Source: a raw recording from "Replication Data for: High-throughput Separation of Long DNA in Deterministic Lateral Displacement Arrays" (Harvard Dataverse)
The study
The authors push purified, stained DNA of different lengths through PDMS arrays designed for deterministic lateral displacement, where tilted pillar rows can move large objects sideways while small ones follow the flow. They vary DNA length, concentration and driving pressure. There are no cells; transport is passive.

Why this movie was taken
It is one of many recordings, one per pressure, used to measure where DNA lies across the channel. Here phage T4 DNA (166 kbp) at 2.3 µg/mL, the lower of two concentrations, is driven at 500 mbar (mean gap speed about 5.8 mm/s) in 5x TE with 3% beta-mercaptoethanol and Pluronic. The view is the array outlet; flow is inferred to run bottom to top. Sample enters along one side beside DNA-free buffer. Grey is widefield YOYO fluorescence from DNA; pillars are unstained (pitch about 18 µm, gaps 2.8 µm, row shift 1/50). 10x, 1.6 µm/pixel, single panel. 220 consecutive frames, 101.7 ms apart, from 18.82 to 41.10 s of a 60 s recording; flow start unknown. With 100 ms exposures, moving DNA is motion-blurred and apparent motion may be aliased. Contrast is fixed, with slight smoothing and gamma 0.7.

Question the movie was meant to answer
At this pressure and concentration, where across the array does the DNA leave, and does its distribution change over time?

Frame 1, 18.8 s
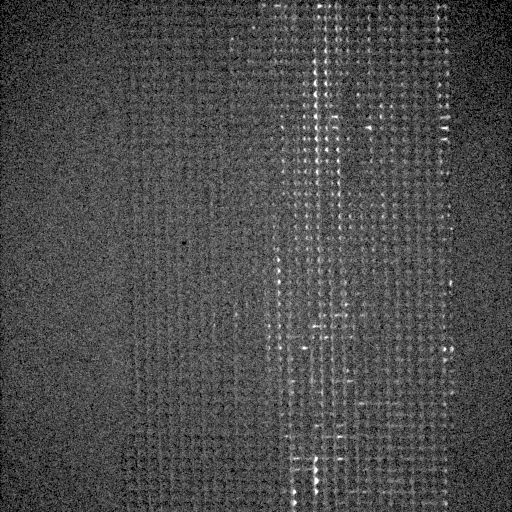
The system is phage T4 DNA, 166 kbp of double helix stained with YOYO, carried passively through tilted rows of PDMS pillars. At rest each molecule is a flexible coil a few micrometres across, similar to the 2.8 µm gaps. From the usual rule for rigid spheres, I estimate that this geometry displaces objects larger than about 0.6 µm, so a relaxed coil should be bumped sideways along the tilt. At about 5.8 mm/s, however, shear and extension between pillars should outpace coil relaxation, so molecules probably stretch, tumble and interact with neighbours and pillars, changing their effective size. The experiment asks where they leave under this drive and whether that exit pattern holds.

The array is already carrying DNA, but unevenly. DNA occupies a little over half its width, brightest in a few lanes near mid-array, weaker from there to one side boundary, which has its own bright edge. The other side is near background, consistent with DNA-free buffer. The 5.8 mm/s applies only inside the gaps; flow slows in the wider spaces between rows, so a molecule probably passes several to a dozen or so rows per exposure. The repeated spots are probably time-averaged DNA in those slower spaces around the pillars. Brightness changes along single lanes, suggesting patchy transport, perhaps transient clusters. Short streaks run across the flow between one pillar and the next downstream, where DNA may be crossing between lanes or snagged. One frame cannot distinguish these or show whether the pattern is steady.

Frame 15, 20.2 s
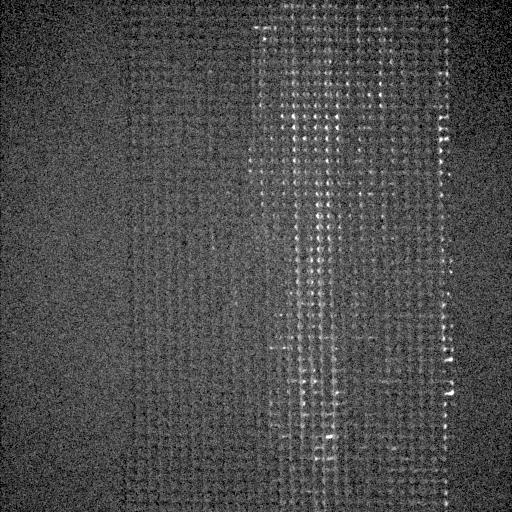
The DNA keeps leaving mid-array in broadly the same band, with a weaker tail reaching the side boundary. The band does not shift consistently over 1.4 s, but its makeup keeps changing as individual lanes brighten and fade, so the steady envelope carries discontinuous traffic.

Unusually bright packets, perhaps compact clusters of several molecules, enter as short streaks and reappear downstream in the same lane, supporting bottom-to-top flow. One near the buffer side can be followed from 19.5 to 19.8 s: its front advances about six, then seven, then twelve rows per exposure, or roughly 1, 1.2 and 2 mm/s. Its streak lengthens and dims as it speeds up, as expected if the DNA is drawn out along the flow. A brighter packet at 18.8–19.1 s makes only about four rows per exposure in the upstream part of the view, so speed is not uniform.

Along the side boundary, a few bright sites in the upstream half stay at the same places while neighbouring lanes flicker, and the boundary brightens further from about 19.3 s. The fixed sites are probably DNA snagged or recirculating there, since freely carried molecules would be swept on.

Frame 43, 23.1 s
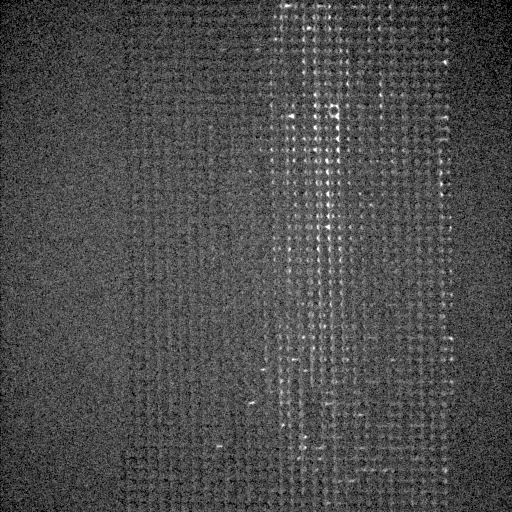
The array keeps delivering most T4 DNA in the same mid-array band, with no lasting sideways drift over these 2.9 s. The strongest traffic passes from one or two lanes to close neighbours and back, which fits uneven packets carried in a stable exit pattern.

Several short, bright dashes now lie up to about five lanes beyond the band on the buffer side. They are probably compact clusters displaced further than single, stretched molecules, but they are too few to shift the exit profile. Within the band, DNA outlines most of a single pillar near the outlet, perhaps draped around it or passing on both sides. Cross-flow streaks are common in the upstream third and in the last few rows but nearly absent between, and most light a given gap for one exposure only. They lie between successive pillars and bridge two lanes, so many are probably DNA crossing sideways rather than strands held in place.

The side boundary carries its own pulse. It brightens at the upstream end by about 21 s, the bright stretch travels along the edge to the outlet end by about 22 s, and the boundary is dimmer by 23 s. The fixed bright sites stay lit while it passes, so slow transport and local holding occur together there.

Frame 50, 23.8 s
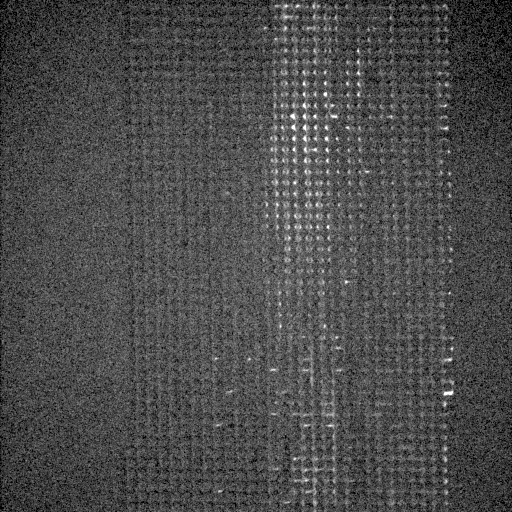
A DNA-rich packet crosses the array, so the discontinuous delivery now has a visible direction. The packet fills mid-array lanes at the upstream end near 23.5 s. Over the next three exposures its trailing edge moves steadily downstream, leaving dimmer lanes behind. Counting about seven or eight pillar rows per exposure gives roughly 1.3–1.4 mm/s, close to the earlier single-streak estimate. Because this packet spans many rows, aliasing is less likely, so I trust that speed and the inferred flow direction more. Its makeup is unresolved; it is probably a local concentration of many molecules, perhaps transiently interacting, fed unevenly from upstream.

The brightest traffic now sits a few lanes nearer the buffer, but within the same band, so this is still lane switching rather than a lasting shift.

DNA signal recurs at two nearby pillars in one row while traffic passes, including the one outlined earlier. Its brightness changes from one exposure to the next, so molecules are probably slowed there and replaced, rather than one strand being held throughout. Sparse bright dashes beyond the band persist.

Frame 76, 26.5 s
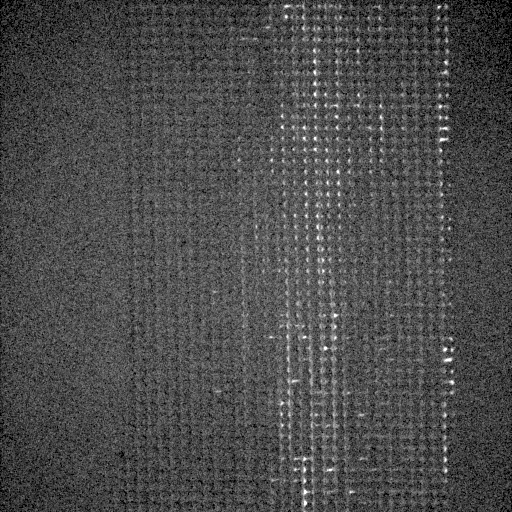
The array keeps releasing T4 DNA in pulses through the same mid-array band, with no lasting sideways shift. The packet seen earlier is followed by weaker traffic, another dense packet fills the downstream half by 26.0 s, and 0.5 s later DNA is sparser there while bright material enters one lane upstream.

Several bright lanes stay continuous over many rows and lean toward the buffer downstream, by about one lane across the view. That is the lean of the pillar columns themselves, which DNA must follow until it crosses to another lane. Unbumped molecules would cross back only about once in 50 rows, so the lean alone does not show that bumping continues. Faint single lanes also appear briefly on either side of the band, so a minority travels outside it.

Short cross-flow streaks recur at nearly the same two pillar sites in one row near the outlet as packets pass. Recurrence at fixed sites favours something local, such as a pillar defect or slow pocket that repeatedly catches passing DNA. Boundary spots also return at the same places, favouring repeated trapping.

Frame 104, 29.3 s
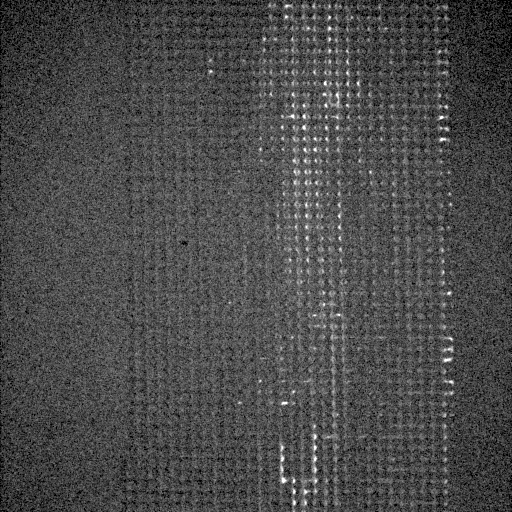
The array keeps passing T4 DNA in pulses down the same mid-array band, with no lasting sideways shift. By 29.3 s a dense stretch occupies the downstream half, and much of the band upstream is sparse.

The new feature is a very bright packet at the inlet-side end of the view. It enters at 29.2 s and by 29.3 s occupies four neighbouring lanes, with the two outer lanes a few rows ahead of the two between them. Short cross-flow dashes link the rear of each outer trail to the inner lane beside it. The outer trails span about four and six rows, which suggests roughly 0.6–1 mm/s if each is one exposure's travel. The uneven front probably means that DNA in adjacent lanes moves at different speeds or arrived at different times, and the dashes may be molecules crossing between lanes. Nothing shows one lane of DNA splitting into two.

One pillar in the downstream half is outlined on and off from 28.4 to 29.3 s, even when nearby traffic thins. This further supports DNA being repeatedly slowed or caught around it, perhaps by a defect. Boundary trapping also persists at the same sites.

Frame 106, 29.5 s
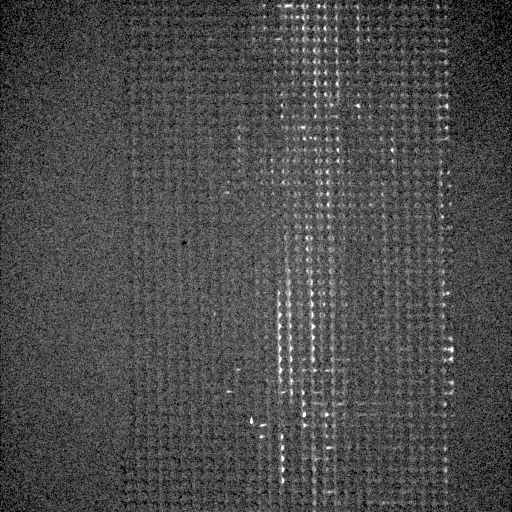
The pillars carry the bright T4 packet downstream in neighbouring lanes. At 29.4 s the two outer lanes still lead and the two lanes between them fill just behind. By 29.5 s DNA in at least three of these lanes has moved on, leaving the inlet end sparser apart from one new short streak.

The fronts advance roughly five to eight rows per exposure, about 1.0–1.4 mm/s, which supports the earlier speed. The lanes lean slightly toward the buffer because they follow the tilted pillar columns, and the main trails show no clear lane change in these two exposures. Only about a dozen rows are covered, too few to tell bumped DNA from DNA that has simply not yet reached its crossing point.

Cross-flow dashes appear beside the packet on its buffer side, probably DNA moving through the slower spaces between successive pillars. Boundary trapping continues, and the mid-array exit band stays put.

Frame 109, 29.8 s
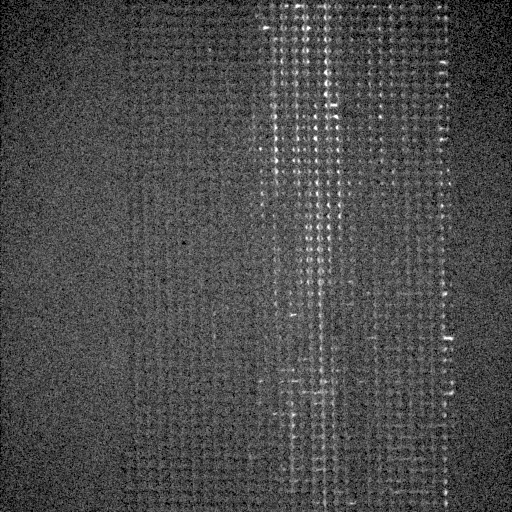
The pillars carry the T4 packet on toward the outlet and keep it in its lanes, leaving sparser traffic behind it upstream. The short bright streak that entered last advances through four exposures, each new trail starting about where the previous one ended, as expected for a compact, DNA-rich cluster blurred by its own travel. Over some 30 rows it stays between the same two pillar columns and so leans toward the buffer with the row tilt. This fits bumping, but it is weak evidence: a molecule that merely follows the flow crosses to the next lane about once in 50 rows, so a good share of such molecules would also keep their lane over 30.

If it is one cluster, it averages about 1.6 mm/s. It is slower near the inlet end, about five rows per exposure, and faster beyond, so 1.3–1.4 mm/s is not typical of every place. One trail is about twice as long as its neighbours, perhaps because the DNA stretches there or other material overlaps in that lane.

Nearer the outlet, a cross-flow dash stays at one gap for three exposures, favouring DNA repeatedly caught there. Boundary trapping persists, and the exit band stays mid-array.

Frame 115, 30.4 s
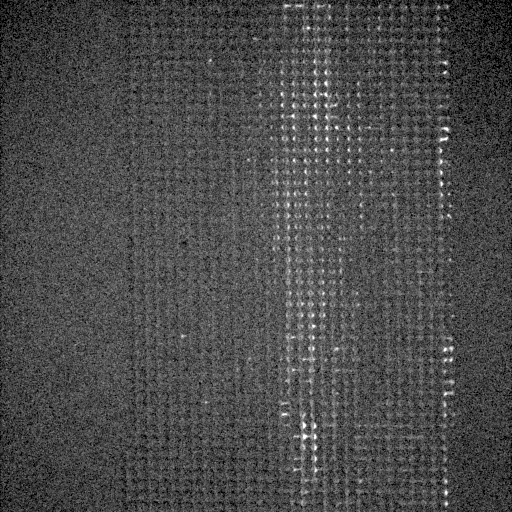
The T4 packet passes toward the outlet and thins, leaving more diffuse DNA over many rows before another dense packet follows. Its front enters by 30.3 s and occupies two adjacent lanes at 30.4 s, roughly five rows further on. That suggests nearer 1 mm/s, slower than the last cluster, so speed probably varies with lane, position, cluster size or hold-ups.

The most informative site is the cross-flow dash nearer the outlet. It is lit in most exposures of this interval, fading by the end, while traffic streams past. At 29.9–30.2 s neighbouring gaps in about the same row also carry sideways dashes, and some lanes step or fan out there. DNA probably crosses between lanes through the spaces between successive pillars here, and at the recurring gap a defect or snagged strand may slow it further, although blur hides individual paths.

A few compact spots lie about eight lanes beyond the band on the buffer side, further than earlier ones, and are perhaps strongly displaced clusters. They are too sparse to alter the mid-array exit profile. Boundary trapping continues.

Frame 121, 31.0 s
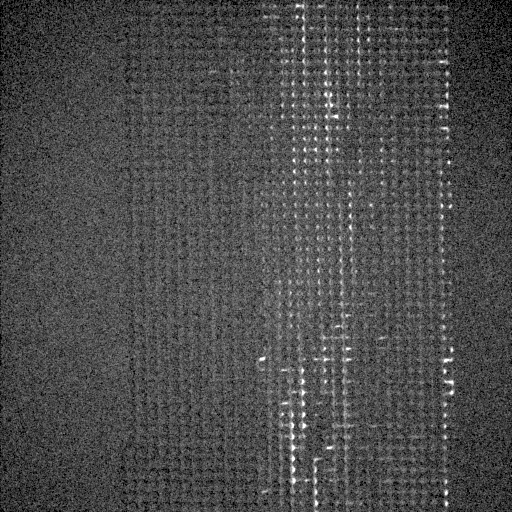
The pillars clear one T4 DNA packet and admit another, and two clusters show DNA moving sideways between lanes. At 30.6–30.7 s a bright cluster in the packet reaches one pillar row, bulges away from the buffer, and then continues downstream in the adjacent lane on that side, joined to its old path by a short cross-flow dash. That is the step expected of DNA that follows the flow instead of being bumped.

A second cluster, two or three lanes to the buffer side of the packets, leaves contiguous trails of about five rows, three rows, then one. By 31.0 s it is a compact dash drawn out sideways in the space between two successive pillars. That is a slowdown from roughly 0.9 to 0.2 mm/s to almost no advance. It has probably entered the slow fluid between pillars and begun to cross too, though snagging on a pillar would also stop it.

The packet's trailing end moves away in one or two lanes, and weaker traffic follows. The next front enters at 30.9 s and climbs five or six rows in one exposure, about 1 mm/s, in lanes roughly one nearer the buffer. This is still lane switching, so the mid-array exit band holds. The cross-flow dash nearer the outlet recurs, and boundary trapping continues.

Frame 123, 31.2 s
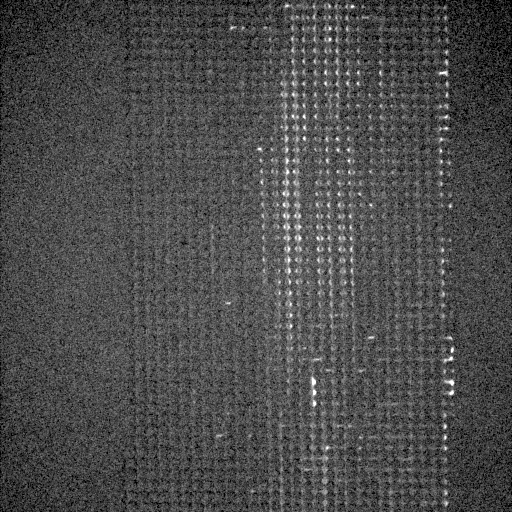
The cluster that stalled on the buffer side gets away by changing lanes, and the pillars carry the next T4 packet toward the outlet. The compact spot is gone at 31.1 s. A faint trail then runs downstream from that row, one lane farther from the buffer, and by 31.2 s another trail continues it to a new bright end spot. If this is the same cluster, it paused for only about one exposure while crossing between two successive pillars, then moved at about 1.2 and then 2 mm/s. A deformable cluster could also have hooked briefly on the pillar as it crossed.

A second, very bright cluster mid-band slows without leaving its lane, with end-to-end trails of about five, five, then three rows. It may be hitching on pillars, or unwinding from them, or meeting slower flow in this part of the array.

The packet's rear clears about seven rows per exposure (~1.3 mm/s). Downstream it occupies several lanes, with DNA passing both sides of many pillars. The exit band holds, and boundary trapping persists.

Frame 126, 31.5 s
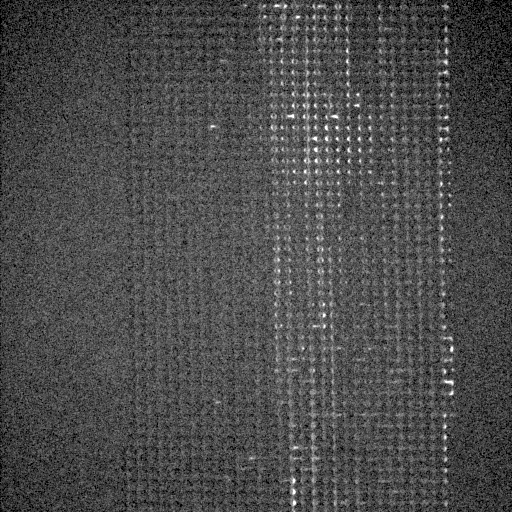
The mid-band T4 DNA cluster that had been slowing frees itself and accelerates, so the hold was brief, as it was for the earlier one. Its trails still run almost end to end but lengthen from about three rows to seven, eleven and then roughly fourteen, or about 0.5 to 2.5 mm/s if it is one cluster. Some of the dimming is expected, because the same DNA is spread over a longer path. The bright knots also give way to a thin, continuous line, which suggests it sheds or uncoils from pillars and stretches into the faster mid-gap stream. It keeps to one pillar column throughout, so it makes no visible step away from the buffer here, which fits bumping but does not prove it.

The packet's rear moves on, and near the outlet DNA then spreads over eight or nine lanes, with wedge-shaped spots in much the same rows for two exposures. Brief slowing there or arriving material could explain this. Another bright cluster enters upstream; boundary trapping persists, and the exit band stays mid-array.

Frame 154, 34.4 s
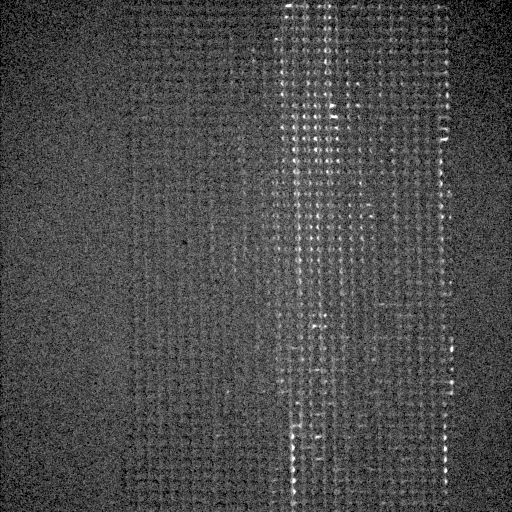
The array keeps exporting T4 DNA in uneven pulses, and the densest of them can be followed from 33.7 to 34.1 s. Its front advances about three, four, seven and then nine rows per exposure, from roughly 0.5 to 1.6 mm/s, while its bright knots give way to a long, nearly continuous trail. It therefore speeds up on leaving the upstream third, probably as DNA slips free of the slower spaces around pillars there and stretches into the mid-gap stream.

This packet travels about two lanes farther from the buffer than the lane in which very bright trails enter at 31.5, 33.0, 33.5 and again at 34.4 s. Uneven feeding or intermittent release upstream probably loads several lanes, one of them repeatedly.

Cross-flow dashes recur close to the outlet and in the upstream third, where the 33.9 s trail also ends in a sideways hook. Near the outlet two gaps light repeatedly, which favours a local catch; upstream the lanes keep changing, as expected of DNA crossing between lanes.

Along the boundary a pulse passes mid-height at about 32.9 s and moves on downstream, so the weaker signal there by 34.4 s is its tail. The exit band fluctuates by a lane or two in width, with no sustained sideways drift.

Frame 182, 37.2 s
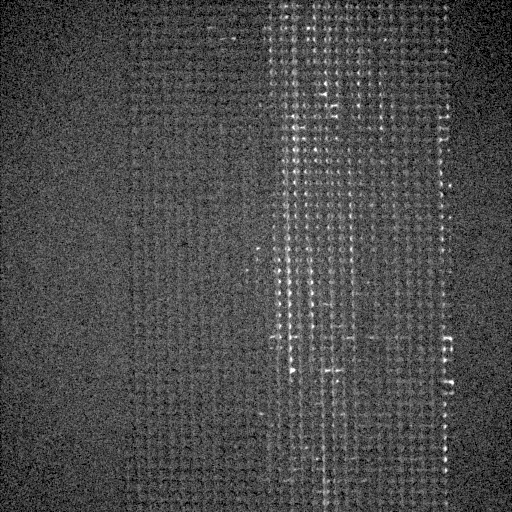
The array goes on exporting T4 DNA in pulses through the mid-array band. Bright clusters enter over roughly five lanes, and some trails appear to step sideways by a lane: away from the buffer at 36.3 s, with a cross-flow dash near the join, and toward it at 36.7 s. The first is the step expected of DNA that slips past the pillars with the flow. The second has no such explanation and is more likely two separate clusters. By 37.2 s, a packet fills several lanes mid-array, leaning toward the buffer with the pillar columns, and a bright knot trails in one of them, perhaps DNA briefly held back or starting to cross.

Cross-flow dashes recur in the rows upstream of mid-array, but in changing lanes and mostly for one exposure each. This weakens a single snagged pillar there and favours repeated crossing between lanes.

Along the side boundary, a fresh pulse of DNA enters upstream and reaches mid-height by about 37 s, while the edge nearer the outlet is still dim. Near the outlet, sparse dashes several lanes beyond the band appear repeatedly, so a small fraction is displaced further, without sustained drift of the main exit band.

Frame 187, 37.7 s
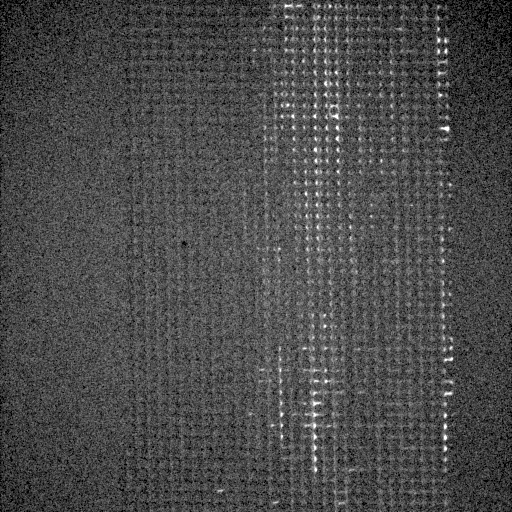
The array passes one T4 DNA packet toward the outlet and admits the next, and the knot behind the first packet does lag. At 37.3 s it is only about one row on, and dimmer, while the packet's rear has advanced roughly eight rows (about 1.4 mm/s). By 37.4 s it has almost gone. It probably caught briefly, or slowed between two pillars while crossing lanes, and then released or shed its DNA.

Nearer the outlet, a bright spot recurs at one pillar through most of the interval and outlines it by 37.7 s; a second site in the same row stays bright at 37.5–37.6 s. With traffic streaming past, this favours repeated holding at particular pillars, though new DNA may replace released DNA.

Two separate lanes carry the next DNA in by 37.6 s. One trail's front then climbs about eight rows, while sideways dashes flank the other, perhaps DNA diverted around pillars. Along the boundary, the pulse that had reached mid-height arrives near the outlet at 37.6–37.7 s, so DNA travels along the edge, more slowly than in the band. The exit band stays mid-array.

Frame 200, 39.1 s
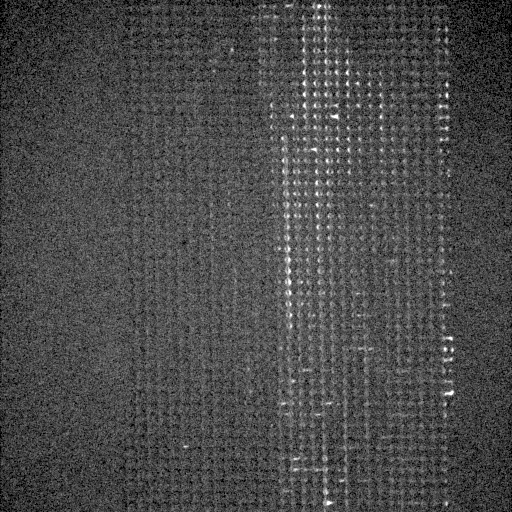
The array keeps exporting T4 DNA in pulses within the same mid-array band, and its densest material now travels along the band's buffer-side edge. At 38.9 s a bright trail lies in one lane near the inlet end; at 39.0 s it is about ten rows farther on in the same lane, and by 39.1 s it is a long, dense trail of about 17 rows farther downstream still. It averages about 1.9 mm/s. It stays between the same two pillar columns and so leans toward the buffer with them, as bumped DNA would, though some unbumped DNA would also keep its lane over this distance. The trail's length suggests DNA drawn out along the flow or several molecules in file, and it lights both sides of many pillars.

The pillar outlined at 37.7 s near the outlet is outlined again at 38.4 s, dims by 38.7 s and brightens again at 39.1 s, while a site about four lanes away in the same row also recurs. This favours repeated catching and replacement over one permanently held strand. Boundary DNA clears near the inlet end as a pulse moves on, and persists just downstream at the fixed sites. A few molecules or clusters still leave beyond the band, with no sustained drift.

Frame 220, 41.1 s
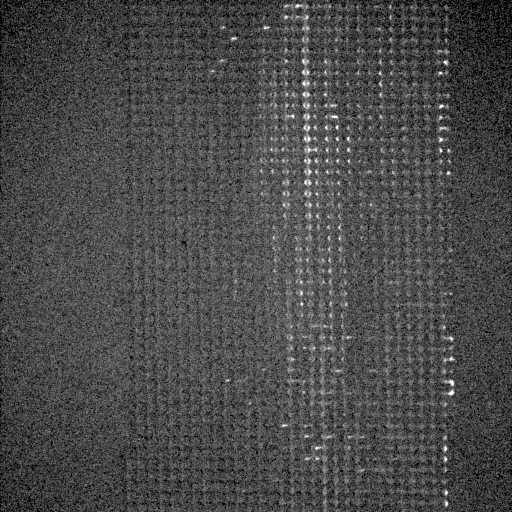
The array keeps exporting T4 DNA in pulses, and its exit pattern stays as it was. Bright trails occupy upstream lanes two apart at 40.1 s and two adjacent lanes at the buffer-side edge at 40.4 s, so that edge is still used; another enters about two to three lanes farther from the buffer at 40.8 s. This last packet can be followed to the outlet: its front covers about nine to fourteen rows per exposure, roughly 2 mm/s, and by 41.1 s it is a nearly continuous lane of about 20 rows while the inlet end is sparse.

The outlined pillar near the outlet and its partner four lanes away light up again, supporting repeated catching. Boundary DNA reappears near the inlet end and now curls around one pillar farther downstream, probably held by slow flow or adhesion. Several compact spots lie up to about eight lanes beyond the band, probably displaced clusters.

Across these 22 s, most DNA leaves mid-array, with a weaker tail to the side boundary and a few outliers toward the buffer. Packets vary its strength and lanes, without sustained drift. Averaged over that time, the band runs parallel to the walls instead of following the pillar columns toward the buffer, so at this drive the DNA as a whole is not being fully bumped in this stretch.

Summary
Pressure carries flexible, YOYO-stained T4 DNA passively through tilted pillar rows. From 18.8 to 41.1 s, most of it moved toward the outlet in a mid-array band, with a weaker tail reaching the side boundary. DNA arrived in uneven packets, followed most closely at 23.5–23.8, 29.3–31.5, 33.7–34.1 and 40.8–41.1 s. Traffic in the band typically advanced six or seven rows per exposure, about 1.0–1.2 mm/s; several bright packets went at only about 0.5–1 mm/s in the upstream third and stretched out at 1.5–2.5 mm/s beyond it. Single trails leaned toward the buffer because they followed the tilted pillar columns, which does not by itself show bumping. The time-averaged band did not lean: it ran parallel to the walls. After half a second, signal from one lane reappeared about equally in that lane and in the next one away from the buffer, mostly through exchange in the upstream half. Two clusters appeared to make this step, at 30.6–30.7 and 31.0–31.1 s. So displacement was probably partial, with molecules slipping back one lane at about the rate set by the 1/50 row shift. DNA repeatedly lit a few pillars near the outlet and along the boundary, while the main band held its place.

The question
The movie answers where DNA leaves clearly, and whether this changes partly. Most leaves in a band about six lanes wide, roughly 45–65% of the way across from the buffer side. Weaker signal continues to the side boundary, and a few compact spots lie beyond the band toward the buffer. The median exit position stayed within a tenth of a lane from one 4.5 s block to the next, while the band's total brightness fluctuated by about 8%. Flow start is unknown and the other 38 s are unseen, so slower change remains possible. In the sister recording at 100 mbar and the same concentration, the brightest lane is about three to four lanes nearer the buffer and follows the pillar columns without measurable lane crossing. The comparison supports weaker displacement at 500 mbar, though it is only one recording each.

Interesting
First, DNA travels in packets even at the lower concentration. Device-scale DNA waves in pillar arrays have been described at about 400 µg/mL of λ DNA, above overlap (PMC10893274); this sample is far more dilute, and its pulses showed no clear period. Molecules may associate transiently, or the feed may be uneven. I am confident of the pulses, not the cause. Mixing two differently labelled T4 samples just before loading, with inlet imaging and brief exposures, would separate these.

Second, DNA lights the spaces between successive pillars in two ways. Most cross-flow dashes last one exposure, occur in the upstream third and the last few rows, and upstream tend to link a lane to the next one away from the buffer, so they are probably lane crossings. A few sites recur: one near the outlet is lit in about two-thirds of exposures, yet its brightness is unrelated from one exposure to the next, which fits catching and rapid replacement. Along the boundary, fixed sites stay lit while pulses travel past at about 0.6 mm/s. Hooking, adhesion, defects and slow flow remain possible causes. Faster, higher-magnification imaging, flushing with buffer, and inspecting or replacing the array would test them.

Third, compact spots lie up to about eight lanes beyond the band (30.4, 41.1 s). They may be clusters that stay bumped where stretched molecules slip through, or DNA that entered nearer the buffer. This is tentative. Tracking from the inlet, measuring cluster brightness and varying pressure would distinguish these.

